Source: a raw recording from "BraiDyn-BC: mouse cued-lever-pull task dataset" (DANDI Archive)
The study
25 mice were imaged over 15 sessions while water-restricted and head-fixed, learning to pull a lever with the right forelimb within 1 s of a tone and hold it for water. The collection relates cortex-wide activity to movement and behavioural change.

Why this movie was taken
It samples training day 3 (64 of 96 trials rewarded) in awake female VG1-GC#54 (VGluT1-Cre::Ai162, 113 days). GCaMP6s in excitatory neurons reports population calcium, not single cells, through intact skull. Left panel: blue-excited fluorescence, fixed contrast. Right panel: blue minus violet dF/F against each pixel's 25th percentile in the clip, -6.0% (black) to +29.5% (white); some vessel signal may remain. Olfactory bulbs top, visual cortex bottom, left hemisphere left. 199 frames, 0-59.4 s, each averaging 9 raw frames (about 0.3 s), blurring fast events; no spatial scale. Tones: 3.8, 44.9, 56.3 s (successful pulls); 10.9, 16.5 s (missed). Water: 4.2, 45.4, 56.5 s. Lever pulled: 4.1-5.5, 18.4, 20.1, 20.7, 22.3-22.9, 27.2-27.8, 28.7-30.0, 34.0, 38.3, 39.5, 40.3, 45.3-47.4, 51.3-51.9, 56.3-59.1 s. Lick contact: 57.4 s. Body movement was also logged.

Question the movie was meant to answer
How, where and when does activity across dorsal cortex vary with tones, lever pulls, water and body movement, if at all?

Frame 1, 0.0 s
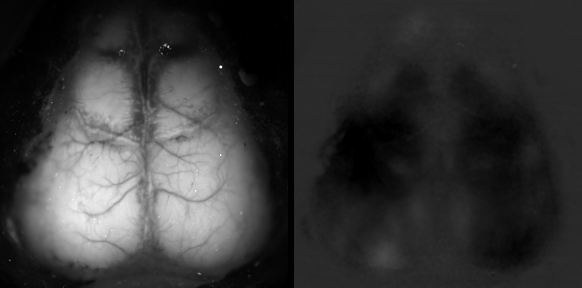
The dorsal cortex of an awake mouse is seen through intact skull: olfactory bulbs in front, then frontal and motor areas, somatosensory cortex at mid-level, retrosplenial cortex along the midline and visual cortex behind. Excitatory neurons carry GCaMP6s, so spiking that lets calcium in raises fluorescence. Each pixel pools many cell bodies and much neuropil, and slow indicator decay outlasts the spikes. In other widefield work, movement and arousal drive broad, often bilateral activity on which sensory and task signals ride. A right-forelimb pull should engage left motor and forelimb somatosensory cortex through crossed pathways, but posture, whisking and licking may recruit both hemispheres. The session tests whether tone, pull and water add anything separable from that.

Now, 3.8 s before the first tone and with no pull logged, the cortex is in a low-activity state. Lateral sensorimotor cortex lies below its own 25th-percentile baseline, most deeply on the left, and much of the right hemisphere is also low. Midline cortex sits near baseline, while a small patch of left posterior, probably visual, cortex is modestly raised, so the quiet is not uniform. The mouse is probably nearly still, because its body load over these first 2 s averages only 0.4 of the session mean; residual haemodynamics could also deepen the negative values.

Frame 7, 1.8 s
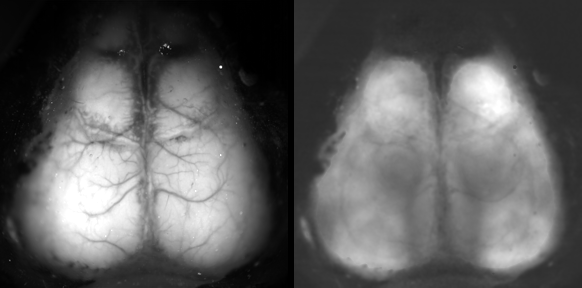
The cortex switches from its quiet state to broad activation in about 1.2 s, before any tone or logged pull. The trough first deepens, and the left visual patch fades. Anterolateral frontal cortex, probably secondary motor, then rises on both sides by 0.6 s. Right visual cortex follows at 0.9 s, first around a still-low centre, while left visual cortex becomes clearly active only by 1.5 s. By 1.8 s excitatory populations are raised almost everywhere, most strongly in right frontal cortex. Medial somatosensory cortex, probably limb and trunk areas, lags in both hemispheres.

This staggered order suggests successive recruitment rather than one uniform brightening, and the fluorescence itself rises, favouring calcium over a purely vascular change. In other widefield studies, arousal and spontaneous movement produce similar bilateral activation, but body load in these 2 s is only 0.4 of the session mean, so a posture shift or limb movement is unlikely. Whisking or a brief arousal that barely loads the body could still drive it, as could a spontaneous slow wave in a quiet, drowsy mouse.

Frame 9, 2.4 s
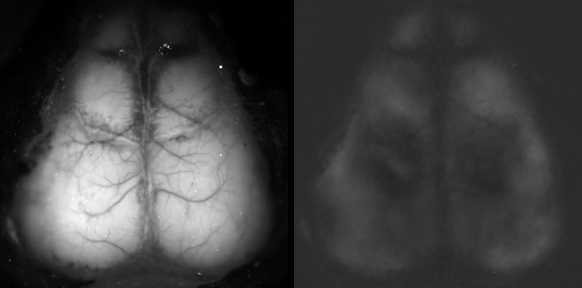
The cortex-wide activation ends almost as fast as it arose. Both hemispheres fall together, and by 2.4 s most cortex is near its own baseline, 1.4 s before the tone, so the active state did not persist. Blue-excited fluorescence drops too, consistent with the excitatory populations ending a shared burst. The strongest signal, in right frontal cortex, roughly halves per 0.3 s frame. That is quick for GCaMP6s, so blood inflow after the burst, incompletely corrected, may steepen the fall.

Medial somatosensory cortex, the last to join, is first back at or below baseline, while frontal cortex and the lateral and posterior margins keep a weak residue. A small oblique patch in left medial somatosensory cortex, perhaps limb or trunk, fades more slowly than its surroundings.

The olfactory bulbs, quiet at the cortical peak, now rise, more on the left. Sniffing could drive VGluT1-expressing mitral and tufted cells there, but breathing is not shown. Body load stays low throughout, at 0.4 and then 0.6 of the session mean, so a spontaneous wave or a brief facial movement fits better than a shift of the body.

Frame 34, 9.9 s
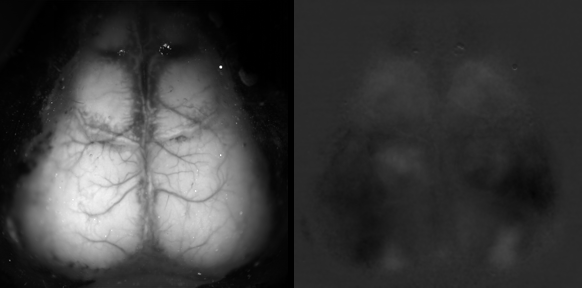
The cortex passes from a broad activation around the first rewarded pull into a long limb somatosensory response. At 3.3 s, before the tone, visual cortex on both sides sits far below baseline. Frontal, midline and somatosensory cortex then rise together in the frame that catches only the tone's first 0.1 s, so this rise probably began before it. By 4.2 s, as the pull begins, visual cortex has joined, more on the left.

By 4.8 s activity has narrowed to medial somatosensory cortex, probably forelimb and hindlimb areas, on both sides but more on the left. The left leads about 1.7-fold at 6.0 s, which fits crossed input from the right forelimb; the right-sided response suggests posture or other limbs contribute. Limb activity peaks near 6.6 s, about 18% left and 13% right, 1.1 s after release, while frontal cortex is quiet. Indicator decay alone would have faded, and body load averages 2.4 times the session mean at 4-6 s and 1.2 at 6-8 s, so continued movement probably drives it. The olfactory bulbs also rise to 7.5 s, perhaps with sniffing.

By 8.7 s activity has shifted to posterior, probably visual, cortex, strongest on the right. At 9.9 s lateral cortex is below baseline, with weak left limb and visual remnants, before the missed tone.

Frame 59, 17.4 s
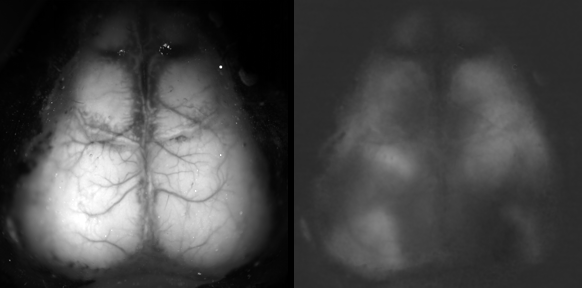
Limb somatosensory cortex activates again after both missed tones, so this pattern does not require a lever pull. Frontal and left visual cortex rise with the 10.9 s tone; by 12.0 s activity is concentrated in limb cortex on both sides, about 1.4 times stronger on the left, and the olfactory bulbs rise. Both tone intervals hold above-average body load (1.4 at 10-12 s, 1.5 at 16-18 s), so limb or postural movement, or an attempted pull, could explain this, with sound-evoked arousal possible. A left bias without a pull weakens it as a sign of the pull itself.

Visual cortex on both sides flares at 13.2 s, subsides by 13.8 s, and fills again with midline cortex at 15.0 s, just after a limb trough, with load only 0.3. By 16.2 s this has reversed: frontal cortex is strongly active and posterior cortex far below baseline, 0.3 s before the tone. This state does not guarantee success.

Limb cortex climbs within 0.6 s of the 16.5 s tone, and at 17.1 s left visual cortex jumps to about 15% against 3% on the right. At 17.4 s limb cortex is still active, compact on the left and broader on the right. This could include preparation for the late 18.4 s pull.

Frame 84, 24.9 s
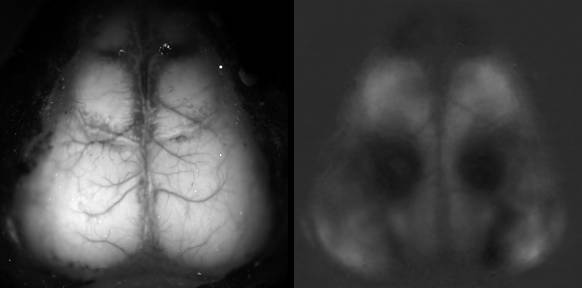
Uncued pulls do not evoke one fixed cortical pattern. Limb somatosensory cortex, already active before the 18.4 s pull, peaks at 18.6-18.9 s on both sides, about 1.3 times stronger on the left, while most frontal cortex is quiet and right visual cortex is low. This continues the left-weighted episode that followed the missed tone, so crossed right-forelimb input may add to posture or several limbs. The olfactory bulbs rise too.

Between the next pulls, visual cortex fires strongly at 20.4 s, to about 23% on the left and 17% on the right, and by 20.7 s frontal cortex takes the lead in a back-to-front sequence. After a trough at 21.9 s, a cortex-wide burst rises within the frame that contains the 22.3 s pull and peaks at 22.5 s, spanning frontal, midline and visual cortex with limb areas weaker and symmetrical. This resembles the opening burst, which had no logged pull, so a shared state change may matter more than the lever.

By 23.7 s lateral sensorimotor cortex is far below baseline, leaving limb patches, stronger on the left. By 24.6 s, without tone or pull, frontal cortex peaks while limb cortex is low, and at 24.9 s lateral visual cortex joins. Network alternation is plausible, though residual haemodynamics could deepen the troughs.

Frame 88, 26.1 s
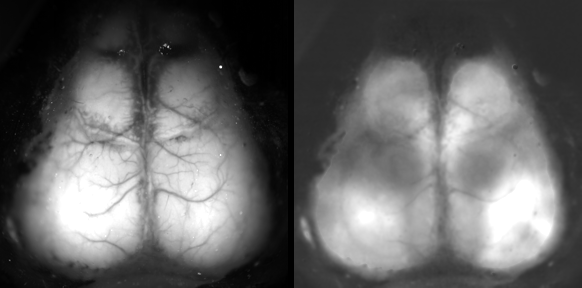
Excitatory neurons across both hemispheres fire together in a new burst, with no tone and 1.1 s before the next logged pull. Frontal activity first fades at 25.2 s as lateral sensorimotor cortex falls below baseline. By 25.8 s lateral cortex has recovered, leaving paired troughs in limb somatosensory cortex and in probable visual cortex. Within the next 0.3 s nearly the whole dorsal cortex rises, including in raw fluorescence, which favours calcium.

Unlike the opening burst, this one is strongest posteriorly: right visual and adjoining parietal cortex, probably reaching the posterior whisker area, peak in front of and beside the former visual trough, whose core still lags, and a smaller left focus lies just in front of its trough. Medial frontal cortex is also strong, limb and left lateral somatosensory areas are weakest, and the olfactory bulbs stay quiet. A jump this fast, too quick to order regions, suggests a shared drive. Body load was low just before (0.5 of the session mean at 24-26 s), so a spontaneous wave or an arousal change is likelier than a body movement. Weak limb activity argues against a forelimb-specific signal, though early pull preparation cannot be excluded.

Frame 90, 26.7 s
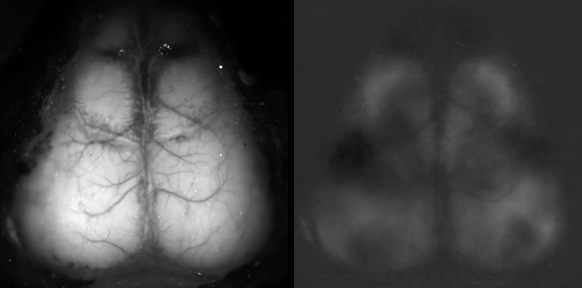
The shared burst collapses within 0.6 s, and excitatory activity breaks back into regional patterns 0.5 s before the next logged pull. Posterior cortex, which peaked highest, loses most: the right visual-parietal focus fades steeply by 26.4 s and keeps only a weak rim around its still-low visual core, while the left focus nearly disappears. Anterolateral frontal cortex, probably secondary motor, retains the clearest remnant on both sides, and a faint medial strip persists on the right. Lateral somatosensory cortex undershoots baseline, most deeply on the left, as after the burst near 22 s.

Raw fluorescence falls too, so synchronous firing has probably ended, but the drop outpaces typical GCaMP6s decay, and post-burst blood inflow may steepen it. The surroundings outside cortex also dim slightly, so scattered light or illumination probably added to the apparent uniformity of the 26.1 s rise. Limb cortex settles near baseline without a left-sided rise, showing no forelimb-specific preparation yet, though the frontal remnant could be preparatory.

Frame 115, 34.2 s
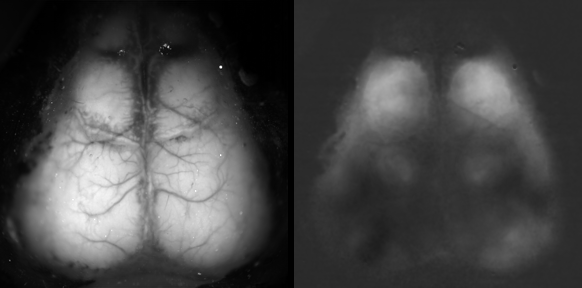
Excitatory neurons fire in another shared burst around the first uncued pull, then limb somatosensory cortex and the olfactory bulbs take over. Frontal and visual cortex jump at 27.0 s and peak at 27.3 s, at about 18% frontally and 15-22% in visual cortex. The first of these frames catches only 0.1 s of the 27.2 s pull, so the burst probably began before it. By 27.9 s limb, visual and bulb signals are modest.

During the longer pull, limb cortex is strong on both sides, more on the right at 29.1 s, peaks near 16% at 29.7 s, and is still symmetrical at 30.6 s, 0.6 s after release. Body load is 2.3 times the session mean at 28-30 s and no water came, so whole-body movement suffices for this pattern; the lack of left bias favours posture or several limbs over right-forelimb input alone. Frontal cortex sinks far below baseline, through reduced firing, residual haemodynamics or both.

By 31.8 s posterior cortex leads, most strongly on the right. Nearly all cortex is active at 33.0 s, limb areas least. Frontal cortex dominates as the 34.0 s pull begins, and at 34.2 s left visual cortex is below baseline and limb patches are faint. Pulls clearly meet different cortical states.

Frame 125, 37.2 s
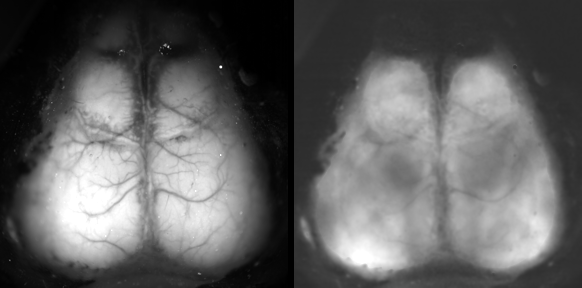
Excitatory neurons across dorsal cortex enter three shared activations in about two seconds, with no tone, pull or water between them. The limb response left open at 34.2 s stays modest: at 34.8 s both limb patches are weakly raised, while lateral visual cortex, stronger on the right, is rising. By 35.1 s nearly all cortex is active, led by frontal and visual areas. At 35.7 s it has collapsed, with lateral sensorimotor cortex below baseline. Anterolateral frontal cortex then rises alone at 36.0 s, 0.3 s before the rest of the cortex joins at 36.3 s, an order also seen at the start of the opening burst. The burst partly fades at 36.6 s, then climbs higher at 37.2 s, when left visual cortex peaks.

The roughly one-second recurrence makes a repeated spontaneous wave in a drowsy mouse more plausible, and body load is average or low (1.0, then 0.6 of the session mean), which speaks against vigorous movement. Limb areas are weaker than their neighbours but do join each burst, and the bulbs stay quiet, arguing against sniffing. Slight brightening outside cortex again suggests scatter or illumination inflates the uniform component, but the shifting regional peaks point to neural activity.

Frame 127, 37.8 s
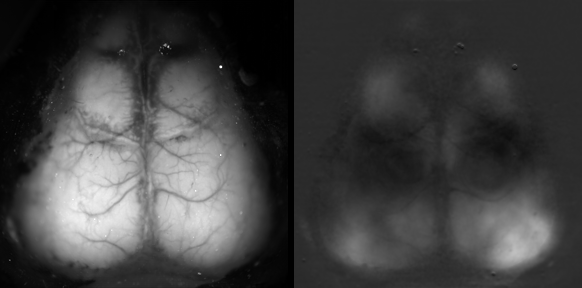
The third shared activation ends and the hemispheres part company: right visual cortex becomes active again while most of the dorsal cortex falls silent. By 37.5 s all regions have dropped together with their relative pattern largely kept, as if a common drive were withdrawn. By 37.8 s somatosensory cortex is below baseline on both sides, leaving weak anterolateral frontal patches and a faint medial strip on the right.

Right visual cortex, having faded with the rest, climbs again within one frame, whereas the left visual focus that led at 37.2 s keeps fading. Opposite changes in neighbouring areas cannot come from scatter or illumination, so this is probably local firing. Activity travelling between the visual cortices, perhaps through callosal connections, or an eye movement or left-field input could produce it; none is shown.

The next pull is 0.5 s away, yet left forelimb cortex sits in a trough, so no forelimb-specific preparation is visible.

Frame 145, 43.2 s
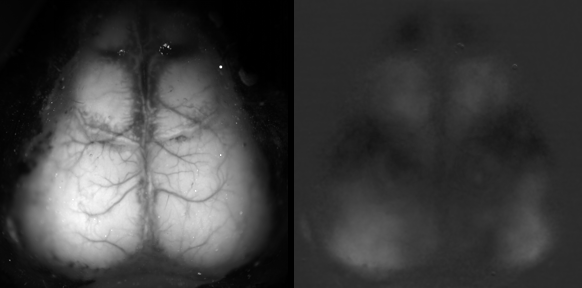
Limb somatosensory cortex and the olfactory bulbs activate together through three uncued pulls, again without water. The limb trough at 37.8 s has reversed by 38.4 s, as most cortex is modestly raised with frontal cortex leading. By 39.6 s, just after the second pull, limb activity is strong and symmetrical, extending posterolaterally, more on the left, while visual cortex is quiet. This argues against right-forelimb input alone; body load of 2.3 times the session mean at 38-40 s supports a bout of whole-body movement, probably with sniffing.

As limb activity persists around the third pull, frontal cortex sinks far below baseline on both sides, deepest at 41.4 s. Reduced firing or residual haemodynamics could explain this. Visual cortex peaks at 41.1 s, more on the left, just before limb signals fade. The limb-then-posterior order also followed the pulls near 4 and 29 s, suggesting a recurring movement-linked sequence.

By 42.3 s limb and bulb signals have gone. With the body now quieter (load 0.5), frontal and especially visual cortex rise together again at 42.6 s, sparing limb cortex, and subside within 0.3 s. At 43.2 s weak frontal and lateral visual activity remains, with lateral somatosensory cortex and the bulbs, especially the left, below baseline.

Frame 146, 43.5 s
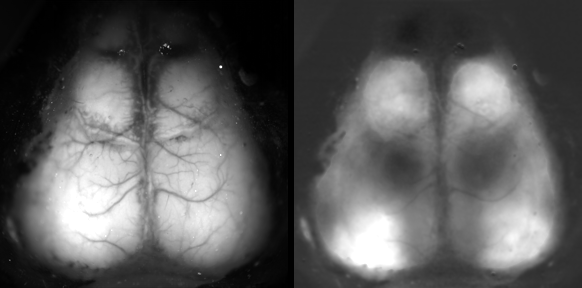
Excitatory neurons across both hemispheres fire in another shared burst, 1.4 s before the tone and 1.8 s before the next logged pull, so neither can have triggered it. Within one 0.3 s frame, the weak frontal and lateral visual activity of 43.2 s grows into strong bilateral peaks, as though a common drive amplified regions already active. Left visual cortex is strongest, unlike the right-led burst at 26.1 s, so the leading hemisphere is not fixed.

Lateral somatosensory cortex, below baseline a frame ago, is now clearly raised, while medial limb cortex rises least, by only about 5%, and is lowest on the left. The olfactory bulbs also remain low. This spared pattern, with body load at half the session mean, argues against strong limb movement, sniffing or right-forelimb preparation; arousal, facial movement or a spontaneous wave is likelier. Raw fluorescence rises too, favouring calcium, though slight brightening outside cortex suggests scatter or illumination inflates the uniform part.

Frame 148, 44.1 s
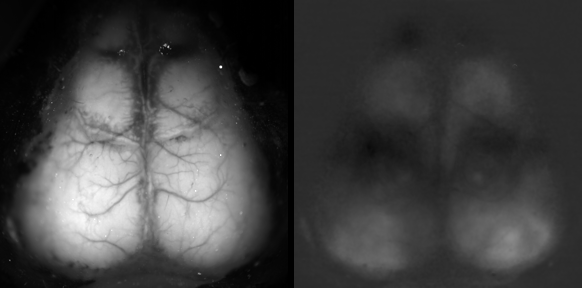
The shared burst ends within 0.6 s, and excitatory activity falls back to weak frontal and visual remnants 0.8 s before the tone. By 43.8 s both hemispheres have dropped together with their regional pattern largely kept, again as if a common drive were withdrawn. Raw fluorescence falls too, though post-burst blood inflow may steepen the decline.

The decay is not symmetrical. Left visual cortex, the strongest region at the peak, falls fastest, so by 44.1 s the right leads. A left-to-right shift also followed the 37.2 s peak, but here right visual cortex only fades more slowly, so renewed firing or interhemispheric spread need not be invoked.

The lowest point moves from medial limb cortex to anterolateral sensorimotor cortex, most deeply on the left, as after earlier bursts. Limb areas stay near baseline with only a tiny, faint right-sided focus, and a medial strip persists on the right. No left forelimb preparation is visible 1.2 s before the pull.

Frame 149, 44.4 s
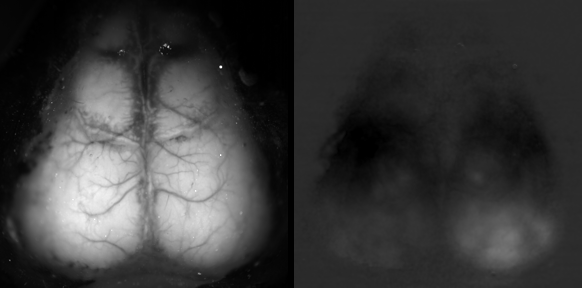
The shared burst gives way to one-sided activity: right visual cortex stays raised while the rest of the dorsal cortex falls quiet, 0.5 s before the tone. Frontal remnants on both sides disappear within one frame, and left visual cortex drops almost to baseline, yet its right counterpart loses only about a quarter of its signal, keeping a strong central focus. The same indicator should decay similarly on both sides, so the hemispheres probably differ in firing. Continued firing on the right could sustain the focus, but its loss is slow enough that lingering indicator may explain much of it, with activity or blood signal cut off faster on the left. It resembles the right-visual persistence of 37.8 s, but without a renewed rise. Left-field input or an eye movement could contribute; neither is shown.

Lateral sensorimotor cortex sinks further below baseline, most deeply on the left, through network silence, post-burst blood inflow or both. Tiny limb foci survive as weak islands, and the left olfactory bulb recovers toward baseline. No left forelimb preparation is visible 0.9 s before the pull.

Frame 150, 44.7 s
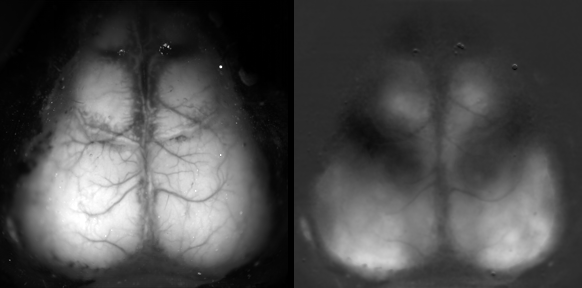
Excitatory neurons in visual and frontal cortex become active together in about 0.3 s, ending the near-quiet just before the 44.9 s tone. Left visual cortex, near baseline a frame ago, now peaks along its posterior edge. The right side, already active, strengthens and spreads forward along its lateral margin, while frontal cortex rises on both sides in foci lying closer to the midline than the anterolateral ones of the opening burst, joined by midline cortex back to the retrosplenial area. Because these areas are separated and left sensorimotor cortex remains below baseline, a shared drive to selected networks is likelier than uniform brightening.

If this 0.3 s average begins at 44.7 s, it may include the tone's first 0.1 s. Yet the right-weighted lateral rise is not specific enough to call auditory, and similar bursts arose without tones. Arousal or a spontaneous wave is plausible; body load is only average over 44-46 s.

The limb foci fade, especially on the left, and the bulbs are low, so strong sniffing or right-forelimb preparation is not evident 0.6 s before the pull.

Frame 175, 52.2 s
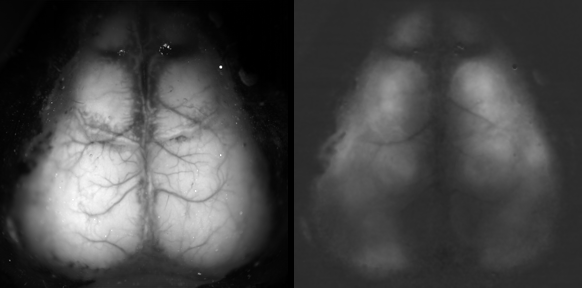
Limb somatosensory cortex takes over during the second rewarded pull, replacing the visual-frontal activity present at the tone. It begins rising by 45.3 s, first slightly more on the right, which still leads at 45.9 s, 0.6 s into the pull. At 47.1 s, with the lever still held, limb areas are stronger and more compact and now favour the left, about 14% against 11%. Body load at 46-48 s is the highest of the clip, 2.6 times the session mean, so whole-body movement probably dominates, with crossed right-forelimb input a possible late addition. The left bias also followed both missed tones, so it marks cued episodes more than completed pulls. No lick contact was logged after this water.

Limb signals fade to equal levels by 48.6 s as frontal cortex sinks below baseline and the bulbs stay raised, repeating the earlier sequence. At 49.8 s left visual cortex is deeply low, yet by 51.0 s, with load only 0.4, both visual cortices are among their strongest, just before an uncued pull at 51.3 s that therefore cannot have caused this. After release, at 52.2 s, activity is frontal and lateral, stronger on the right, with only modest limb signals; whisker or facial movement may contribute.

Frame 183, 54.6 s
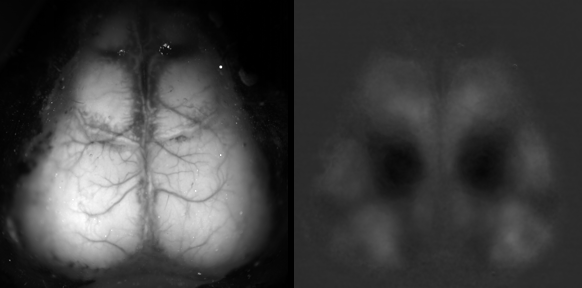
Limb somatosensory cortex moves from modest activity to a deep bilateral low over the 2.7 s after the pull. It stands out more clearly at 52.5 s as frontal activity declines, then fades by 53.1 s. The olfactory bulbs fade with it by 53.7 s, so a weaker limb-and-bulb response did accompany this pull, probably as movement and sniffing subsided.

Silence arrives region by region. Posteromedial cortex falls below baseline first, leaving small lateral visual foci, and left visual cortex is lowest at 53.7 s. By 54.3 s the minimum has moved forward into both limb areas and adjoining somatosensory cortex, while medial frontal and visual cortex recover.

By 54.6 s lateral somatosensory cortex is recovering too, leaving two compact, nearly symmetrical limb troughs. Reduced limb input in a still mouse is plausible, with residual haemodynamics perhaps deepening them. Similar troughs preceded the 26.1 s burst. No tone or pull falls in this interval, so the reorganisation is not directly cued.

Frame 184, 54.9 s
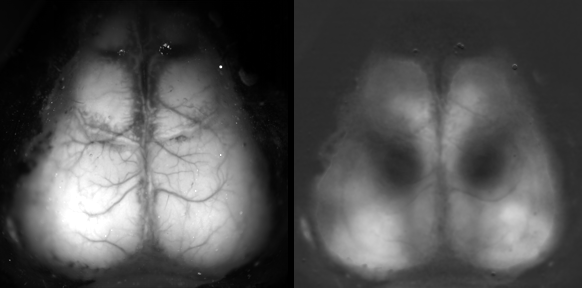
Excitatory neurons in visual and medial frontal cortex fire in a new shared burst, 1.4 s before the tone and with no pull under way, so neither triggered it. Within one 0.3 s frame, the weak frontal and lateral visual activity of 54.6 s grows into strong bilateral peaks, broad in left visual cortex and more focal laterally on the right. Activity also spreads along medial, probably retrosplenial, cortex.

Both limb troughs climb too, but only to about baseline, far less than visual cortex. A drive weighted toward selected networks fits this better than uniform brightening. Paired limb troughs also preceded the bursts at 15.0 and 26.1 s, suggesting a recurring state, though three cases do not establish prediction.

Raw fluorescence rises, favouring calcium. Body load averages 0.3 of the session mean at 54-56 s, among the lowest values of the clip, so body movement is an unlikely cause; a spontaneous wave in a still mouse or a change in arousal fits better, and small facial movements remain possible. Low limb and bulb signals likewise argue against strong limb movement, sniffing or right-forelimb preparation.

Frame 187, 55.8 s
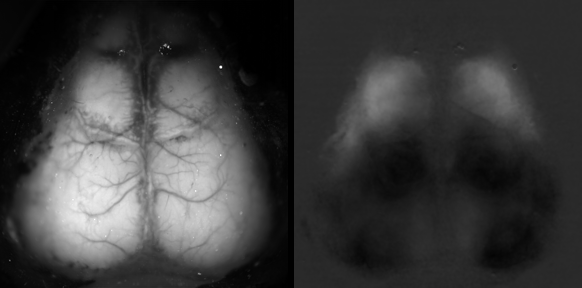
The shared burst ends from back to front, and activity moves into anterolateral frontal cortex, probably secondary motor, 0.5 s before the tone. Both visual cortices lose half their peaks by 55.2 s and are near baseline by 55.5 s. Medial frontal cortex also fades, but its anterolateral neighbour holds and then rises on both sides from 55.5 s, and by 55.8 s it is slightly stronger on the left, with a tail along the left lateral margin. Meanwhile limb and visual cortex sink below baseline, leaving retrosplenial cortex only slightly low. Visual cortex also gave way to frontal cortex after the 15.0 s burst, so this is a recurring sequence.

Opposite changes in front and back rule out a uniform illumination or scatter effect. Frontal firing has probably been renewed as posterior drive is withdrawn, though post-burst blood inflow may deepen the troughs. In other mice, anterolateral motor cortex takes part in lick planning (PMC10620095), so facial movement or licking preparation is possible but not shown.

A frontal-high, visual-low state also preceded the missed 16.5 s tone, so it need not signal success. The left limb trough shows no right-forelimb preparation yet.

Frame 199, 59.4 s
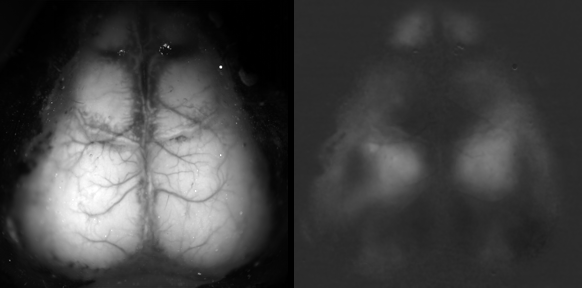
Limb somatosensory cortex takes over during the third rewarded pull, but builds slowly over about 3 s. Anterolateral frontal activity, already present before the 56.3 s tone, persists through pull, water and the 57.4 s lick without a distinct step, so licking may sustain it but did not start it. By 56.4 s the limb troughs have recovered to slightly above baseline, while right visual cortex stays low. The left limb area then leads the right from 57.0 to 58.2 s, nearly twofold at 57.6 s. All three rewarded pulls thus show a left bias at some stage, but both missed tones did too, so crossed input from a moving or readied right forelimb is only one explanation.

The olfactory bulbs rise from 57.6 s, probably with sniffing, and left visual cortex is weakly active. At 59.4 s, 0.3 s after release, limb activity is strongest and nearly symmetrical while frontal cortex has faded and body load is up (1.4 at 58-60 s), suggesting release or postural movement.

Across the clip, limb activity follows body load (rank correlation about 0.7 over 2 s averages), and limb cortex rises within about a second of all five tones, pulled or missed, whereas water shows no clearly separable response.

